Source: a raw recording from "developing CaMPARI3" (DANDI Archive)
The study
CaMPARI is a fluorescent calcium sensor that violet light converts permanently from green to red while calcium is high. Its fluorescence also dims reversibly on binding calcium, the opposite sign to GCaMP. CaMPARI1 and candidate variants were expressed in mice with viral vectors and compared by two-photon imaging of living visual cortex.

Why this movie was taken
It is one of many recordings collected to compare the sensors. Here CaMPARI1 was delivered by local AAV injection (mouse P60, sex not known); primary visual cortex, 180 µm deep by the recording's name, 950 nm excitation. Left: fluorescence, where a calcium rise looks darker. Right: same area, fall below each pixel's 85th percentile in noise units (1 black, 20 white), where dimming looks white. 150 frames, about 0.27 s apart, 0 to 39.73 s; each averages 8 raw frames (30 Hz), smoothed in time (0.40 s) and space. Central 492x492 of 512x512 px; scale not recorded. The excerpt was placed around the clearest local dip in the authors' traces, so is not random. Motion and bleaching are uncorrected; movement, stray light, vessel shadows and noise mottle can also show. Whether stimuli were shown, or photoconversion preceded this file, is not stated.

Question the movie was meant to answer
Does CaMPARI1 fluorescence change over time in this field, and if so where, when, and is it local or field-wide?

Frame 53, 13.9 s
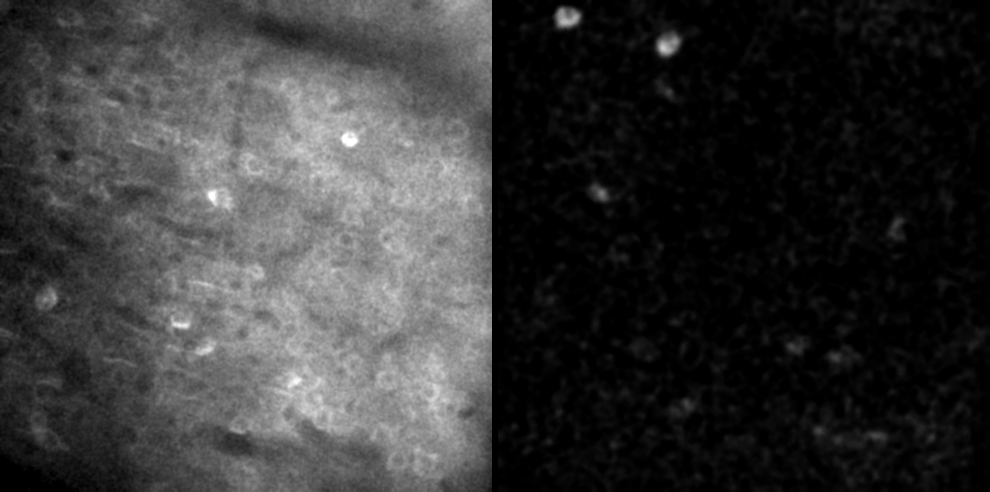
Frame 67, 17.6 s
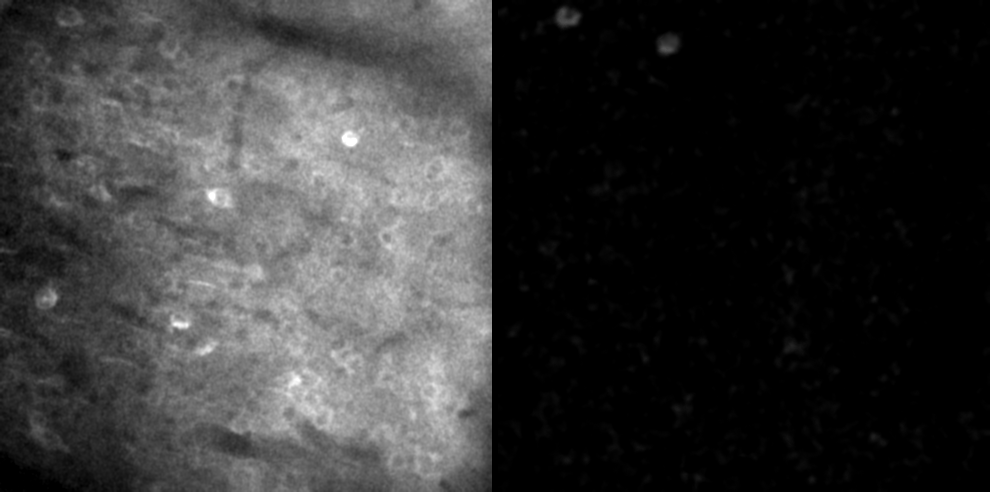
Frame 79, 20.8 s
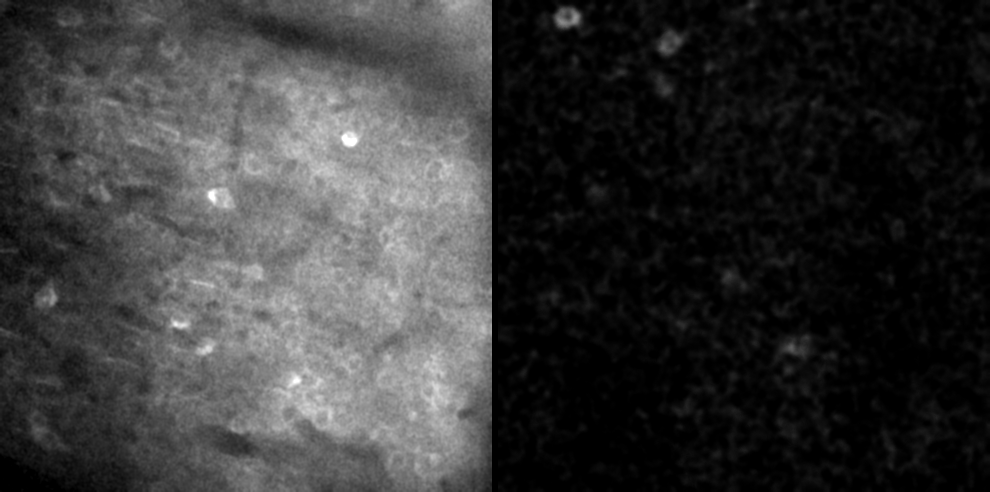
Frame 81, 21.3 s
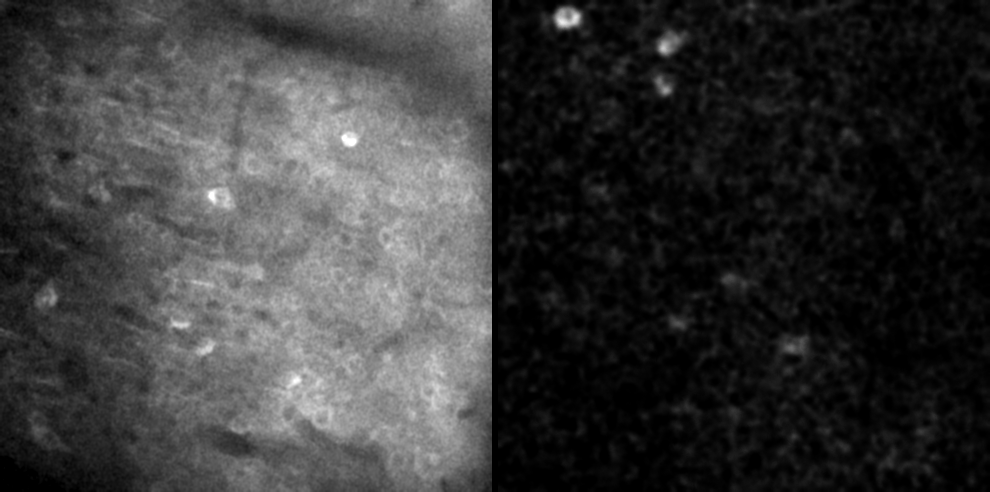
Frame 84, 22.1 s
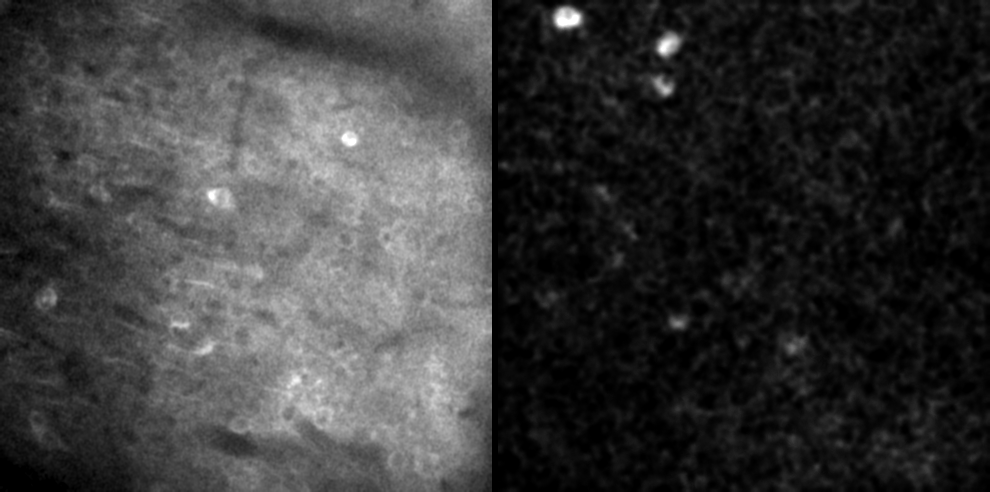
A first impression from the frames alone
A patch that stays dimmed between bouts and strengthens when most of the field is recovering. This patch is clearest relative to its surroundings near 15.7 s and again as a compact spot at 26.9 to 28.3 s, both times about 7 to 8 s after the field-wide onset and while most other signals are fading. It also rises at 19.2 to 20.3 s and 31.7 s, before or at the start of the next field-wide dimming. In the third bout it is instead clear during the bout, at about 34.7 s. Possible readings are an OFF-responding or spontaneously active neuron, or a non-neuronal cell with slow calcium. It is weak, so a local drift against the bright reference is also possible.

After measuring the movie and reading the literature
One cell lingers dim after most others recover
One small cell in a mouse's visual cortex dims with its neighbours, a sign of raised calcium, in all three activity bouts of a 40-second clip, and after two of them it stays dim for seconds longer than the slow sensor alone would predict, as some other cells also do.

The tests that would settle this, aligning the cell to a stimulus log and averaging the full 321 s recording, could not be run. The headline claim, that the patch strengthens while the field recovers, is not secure. At 15.7 s the patch holds a plateau. At 26-28 s it falls again by 3-4%, but 18% of grid spots show as large a step somewhere in the clip.

The patch itself is real. It sits on a faint cell-sized body near x 295, y 349 and reappears in 5 of 5 windows. Its change relative to surround is among the largest in the field at 26-28 s (z -5.6) and between bouts (z -4.2). It dims in 3 of 3 bouts and correlates 0.89 with its surround, so it is not out of step. What sets it apart is slow recovery: of 15 responding spots, it alone keeps over 70% of its bout signal in quiet frames, by thresholds set after seeing it.

Lateral shifts stay below 0.3 px, and a simulated 0.3 px shift changes the ratio by at most 0.14%. Against this, shifts statistically explain half the ratio's variance, and a sharpness proxy correlates with it at 0.61. The proxy remains low after 38 s, when the patch has recovered, so focus is unlikely as the whole cause, but axial movement was not measured.

Bouts here recur about every 12 s. In 5 of 6 excerpts first onsets fall at similar raw-frame phase, although fitted periods vary. That suggests 4 s gratings with 8 s blank, as in an earlier CaMPARI study, but no file says so. On this assumption, the sensor's in vitro unbinding rate predicts 5-6% dimming about 3.5 s after offset. The patch shows 16%, 18% and 5% in the three cycles. The excess in the first two survives changes in neuropil factor, radius and assumed offset. It is not unique: 7 of 15 spots exceed the tail in cycle 1, 5 of 15 in cycle 2, none in cycle 3, and 4 of 15 in both of the first two.

I infer a bout-driven neuron with prolonged calcium after some bouts, seen through a slow sensor. Why it is prolonged, and whether it is a neuron at all, is untested. An OFF cell is not excluded but has no secure event supporting it.

Under a matched rule 0 of 294 spots in five other movies repeat it. The nearest paper opened, PMC9871923, scores the same sensor only during gratings. What remains is one cell in one excerpt chosen for a clear dip: an ordinary case of a known kind.

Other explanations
1) Offset (OFF) response: about 8%. For: the trace falls again near 26-28 s. Against: that step is not significant once window choice is allowed for (18% of grid spots); 15.7 s is a plateau; cycle 3 has none; the cell dims in 3 of 3 bouts. Untested without a stimulus log.
2) Spontaneous firing on top of bout drive: not separable from the best explanation with three cycles, and included in its 70%. For: late level varies by cycle; 4 of 5 other movies hold field-independent spots. Against: 4 of 15 spots here share the cycle 1-2 excess.
3) Sensor kinetics alone: about 8%. For: cycle 3 fits (4.9 vs 5.8%), and in vitro k_off may not hold in vivo. Against: about three-fold excess in cycles 1-2, and one cell, (180,323), recovers faster than the predicted tail.
4) Slow calcium in a glial cell: about 7%. For: small, looks filled. Against: dims with the bouts, 3 of 3. Cell type untested.
5) Focus change, local drift or blood shadow: about 7%. For: R2 0.52 with shifts, r 0.61 with the sharpness proxy. Against: simulated lateral effect at most 0.14%; sharpness still low when the patch has recovered; the dimming is confined to the cell body.

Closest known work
Nearest: PMC9871923 (opened, passages). Same sensor, region, wavelength and reversible dimming during 4 s gratings with 4 or 8 s gray, lightly anesthetized mice. Differs: it scores only the 4 s stimulus and, in what I read, describes no post-stimulus dimming. What is left as new is only one cell's slow recovery after two of three bouts.
PMC6202339 (opened, passages): 4 s grating, 8 s blank, CaMPARI1 k_off 0.29 per s; explains slow recovery. Its V1 imaging is CaMPARI2.
PMC4537103 (opened, passages): late reactivation of mouse V1 neurons after a brief grating flash, starting after hundreds of ms and lasting about 2 s. Awake mice, Fura-2; earlier and shorter than here.
PMC4338011 (opened, passages): spontaneous calcium activity in anesthetized mouse V1, more correlated than awake. No matching single-cell pattern read.
PMC10570384 (opened, passages): the 4 s + 8 s grating protocol for photoconversion, CaMPARI2.

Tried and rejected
Rejected: lateral motion, steady bleaching, noise as the cause of the dimming itself, the pure sensor tail for cycles 1-2. Not rejected: noise for the 15.7 s and 26-28 s strengthening; axial movement (proxy only). Withdrawn from my first report: that 4 of 5 other movies repeat this finding; those spots are field-independent, whereas the patch follows the field.
Processing: the 0.4 s smoothing and 8-frame averaging are too short to make a tail of several seconds. The 85th-percentile reference keeps a persistently dim pixel white, but surround-corrected raw fluorescence shows the same. Excerpting matters: the clip was chosen for a clear dip and holds three bouts. No depth projection is described. Fluorescence was recovered from 8-bit frames by undoing the stated contrast and gamma.
Positive controls: the measurements recover the strong responders near (70,16) and (170,45). A first alignment script failed on a software argument.

